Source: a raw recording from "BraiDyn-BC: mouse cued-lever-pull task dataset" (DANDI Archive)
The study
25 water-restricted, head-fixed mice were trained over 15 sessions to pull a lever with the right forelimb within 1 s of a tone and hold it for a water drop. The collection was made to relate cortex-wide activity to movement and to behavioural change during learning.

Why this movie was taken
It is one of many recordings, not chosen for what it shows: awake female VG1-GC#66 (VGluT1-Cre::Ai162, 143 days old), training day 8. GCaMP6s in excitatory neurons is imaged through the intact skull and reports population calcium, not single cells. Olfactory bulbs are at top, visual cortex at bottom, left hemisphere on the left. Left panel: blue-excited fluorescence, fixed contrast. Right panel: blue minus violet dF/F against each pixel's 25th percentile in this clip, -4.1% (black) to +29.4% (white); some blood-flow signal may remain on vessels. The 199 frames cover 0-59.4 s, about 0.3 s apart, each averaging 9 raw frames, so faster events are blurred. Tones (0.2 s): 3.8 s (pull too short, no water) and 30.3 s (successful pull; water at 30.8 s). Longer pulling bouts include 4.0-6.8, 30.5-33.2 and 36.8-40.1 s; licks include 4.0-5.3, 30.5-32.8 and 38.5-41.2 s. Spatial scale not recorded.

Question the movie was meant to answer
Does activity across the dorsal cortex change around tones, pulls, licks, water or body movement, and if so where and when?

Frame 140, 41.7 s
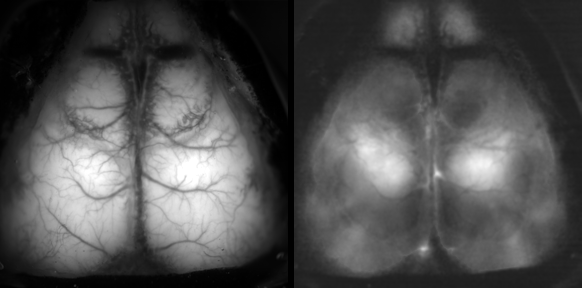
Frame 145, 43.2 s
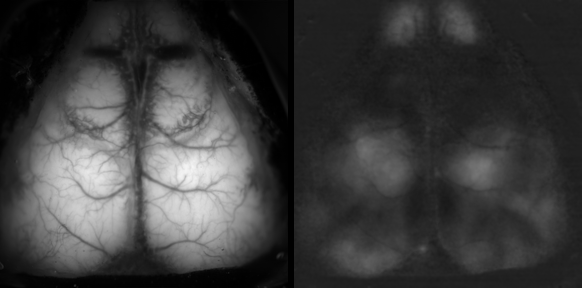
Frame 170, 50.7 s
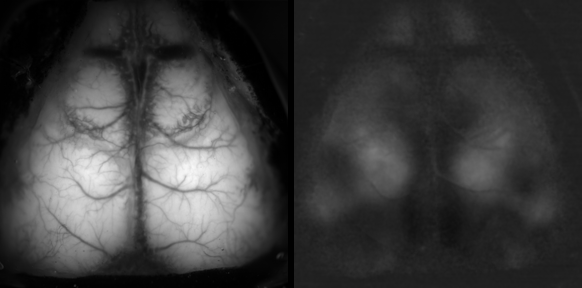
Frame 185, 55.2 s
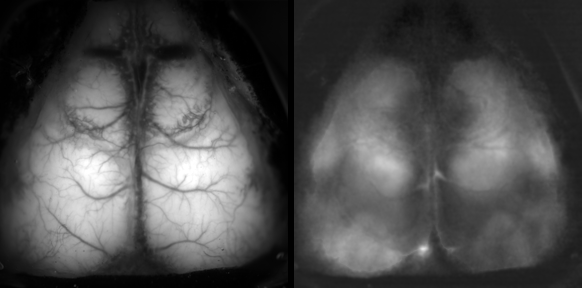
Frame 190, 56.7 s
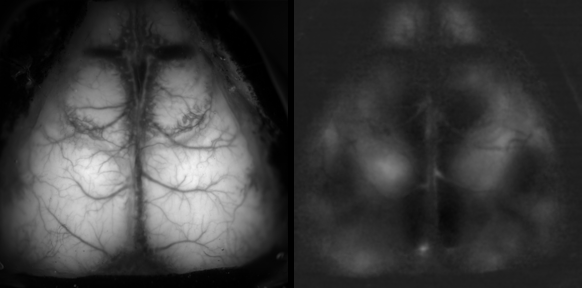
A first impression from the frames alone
A deep posterior silence is followed about 1.8 s later by the largest visual burst of the clip, without tone, pull or lick. Frames: at 45.6 s visual and posterior parietal cortex are black on both sides while frontal cortex is less affected. At 47.4 s bilateral visual cortex is near saturation, the central limb patches barely respond, and retrosplenial cortex rises weakly. A smaller version occurs at the end: a low sheet at 57.6 s, then visual ignition at 58.5-58.8 s. Inference: this could be a local down-state followed by a synchronous rebound, or a blink, saccade or sudden light reaching a visual system in a low state. The 22.8 s trough was not followed by such a burst, so a trough alone is not sufficient.

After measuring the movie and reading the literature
Visual cortex bursts: little link to earlier dips
Both visual cortices of one awake mouse flared for about half a second 1.8 s after a quiet dip, but in three one-minute clips of this mouse only 5 of 30 such dips were followed by a flare at about that delay, close to the 13% expected at any moment; the cause of the flares was not tested.

What could not be tested comes first: no eye video, pupil trace, 30 Hz trace or violet trace was available, so the cause of the burst is open.

What is seen is solid. Posterior cortex dimmed at 45.6 s and both visual cortices flared at 47.4 s. V1 rose from about 4% to 26.5% in one 0.3 s frame, halved in the next, and was at the floor again by 48.6 s. The blue panel alone shows the same swing, off-brain background did not change, and the limb patches stayed flat. Averaging nine raw frames could merge faster events but not create this.

The framing needs trimming. Equal troughs occur at 3.9, 22.8 and 48.6 s. A lever pull at 45.9 s lies between trough and burst. The opening episode is nearly as tall.

The proposed order, silence then rebound after 1.8 s, is not supported. I counted 22 V1-led bursts in six one-minute clips, 20 of them in this mouse (2, 12 and 6 in three clips). V1 1.2-2.1 s earlier was at the 48th percentile against 50 expected (p=0.34), and 5 of 30 troughs in this mouse were followed at that lag, base rate 13%. Trough depth did not predict later burst size in any of six movies.

One result goes the other way. The lowest V1 value 0.6-1.2 s before bursts is lower than expected (percentile 0.27 against 0.37, p=0.014; held-out clips of the same mouse p=0.027). It is uncorrected, the window mean is not significant, and selecting steep rises favours low starts. A weak short-lag link therefore remains possible, and I give rebound 12% rather than dismiss it.

The embossed vessels in the burst frame look like a head jerk. Aligning a motionless image carrying the measured brightness gives -0.22 px, against about -0.23 px measured. Since the authors align on blue images and move both channels, the burst probably caused the relief. This is inference from my simulation, not their code.

For the cause, a visual-system event is favoured but untested. V1 responds to saccades even with the retina silenced, yet 12 bursts in one minute exceed the published head-fixed saccade rate. Blurred 5-Hz bouts are a serious rival; interictal-like events are less likely.

The passages read in the source paper do not describe these bursts. What remains new is small: frequent V1-led bursts in one mouse, worth checking against its eye video.

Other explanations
1. Down-state then rebound (about 12%). For: this sequence and the short-lag hint above. Against: no link at 1.2-2.1 s; depth against later burst size gives Spearman -0.06 to 0.18, p from 0.11 to 0.63, in all six movies; equally deep dips at 22.8 and 48.6 s have no burst; some bursts start from high levels (pre-burst percentile up to 0.90).
2. Saccade, blink or light change: favoured, untested. For: V1 responds to saccades even after retinal TTX; one burst in mouse #73 is strongly asymmetric (right 33%, left 7%). Against: 12 V1-led bursts in one minute exceed the 3.1 saccades/min reported in head-fixed mice.
3. Spontaneous V1 3-5 Hz bout blurred by GCaMP6s and 9-frame averaging (about 20%). For: published spontaneous bouts last about 0.5 s. Against: oscillation cannot be resolved; published mean rate is about 2/min.
4. Interictal-like GCaMP-line event (about 8%). For: brief, >10%, bilateral. Against: those favour antero-lateral cortex and are rarer or smaller in visual cortex; the authors report none. Width is untestable at 0.3 s.
5. Motion, registration, projection or averaging as cause (<3%). Registration displacement is estimated on blue and applied to both channels. A motionless simulation predicts -0.22 px at frame 159 against about -0.23 px measured (coefficient 0.37, calibrated about 1.6 per px); |r|=0.79 in y, 0.58 in x. It used generic cross-correlation, not the authors' code, and a small real head twitch is not excluded. Averaging could merge several fast events into one and lower the peak, but cannot create it. The 25th-percentile baseline shifts offset, not timing.
6. Light into the camera (<3%): off-brain background +0.1%.

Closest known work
Nearest: PMC9534749 (passages opened): saccades evoke brief V1 responses, even after retinal TTX. Same: V1 response without a task event. Differs: electrophysiology with eye tracking.
PMC10506534 (passages opened): saccade-responsive visual neurons, also on a gray screen. Differs: two-photon cells.
PMC12894671 (passages opened): wide-field voltage imaging; spontaneous 5-Hz bouts in V1, evoked bouts shared with retrosplenial cortex. Same: place and duration. Differs: voltage, oscillation resolved.
PMC5604087 (passages opened): brief, large, bilateral epileptiform events. Differs: antero-lateral, other lines.
PMC5444901 (not opened; abstract): up/down transitions.
Left as new: only the description of frequent V1-led bursts in one mouse (20 in 3 one-minute clips); no new mechanism.

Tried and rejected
The first lag test (1.2-2.1 s) missed shorter lags, including the reader's second example (low at 57.6 s, burst at 58.5 s), so it was extended to five windows, two statistics and a held-out split; this exposed the short-lag hint. With 22 bursts, a rule confined to rare deep troughs is not excluded. Phase correlation found shifts of at most 0.06 px but gradient regression found about 0.2 px, so the first was insensitive. A first registration simulation failed and was redone. ROIs and burst thresholds were set by hand; absolute dF/F thresholds may under-count in other mice.

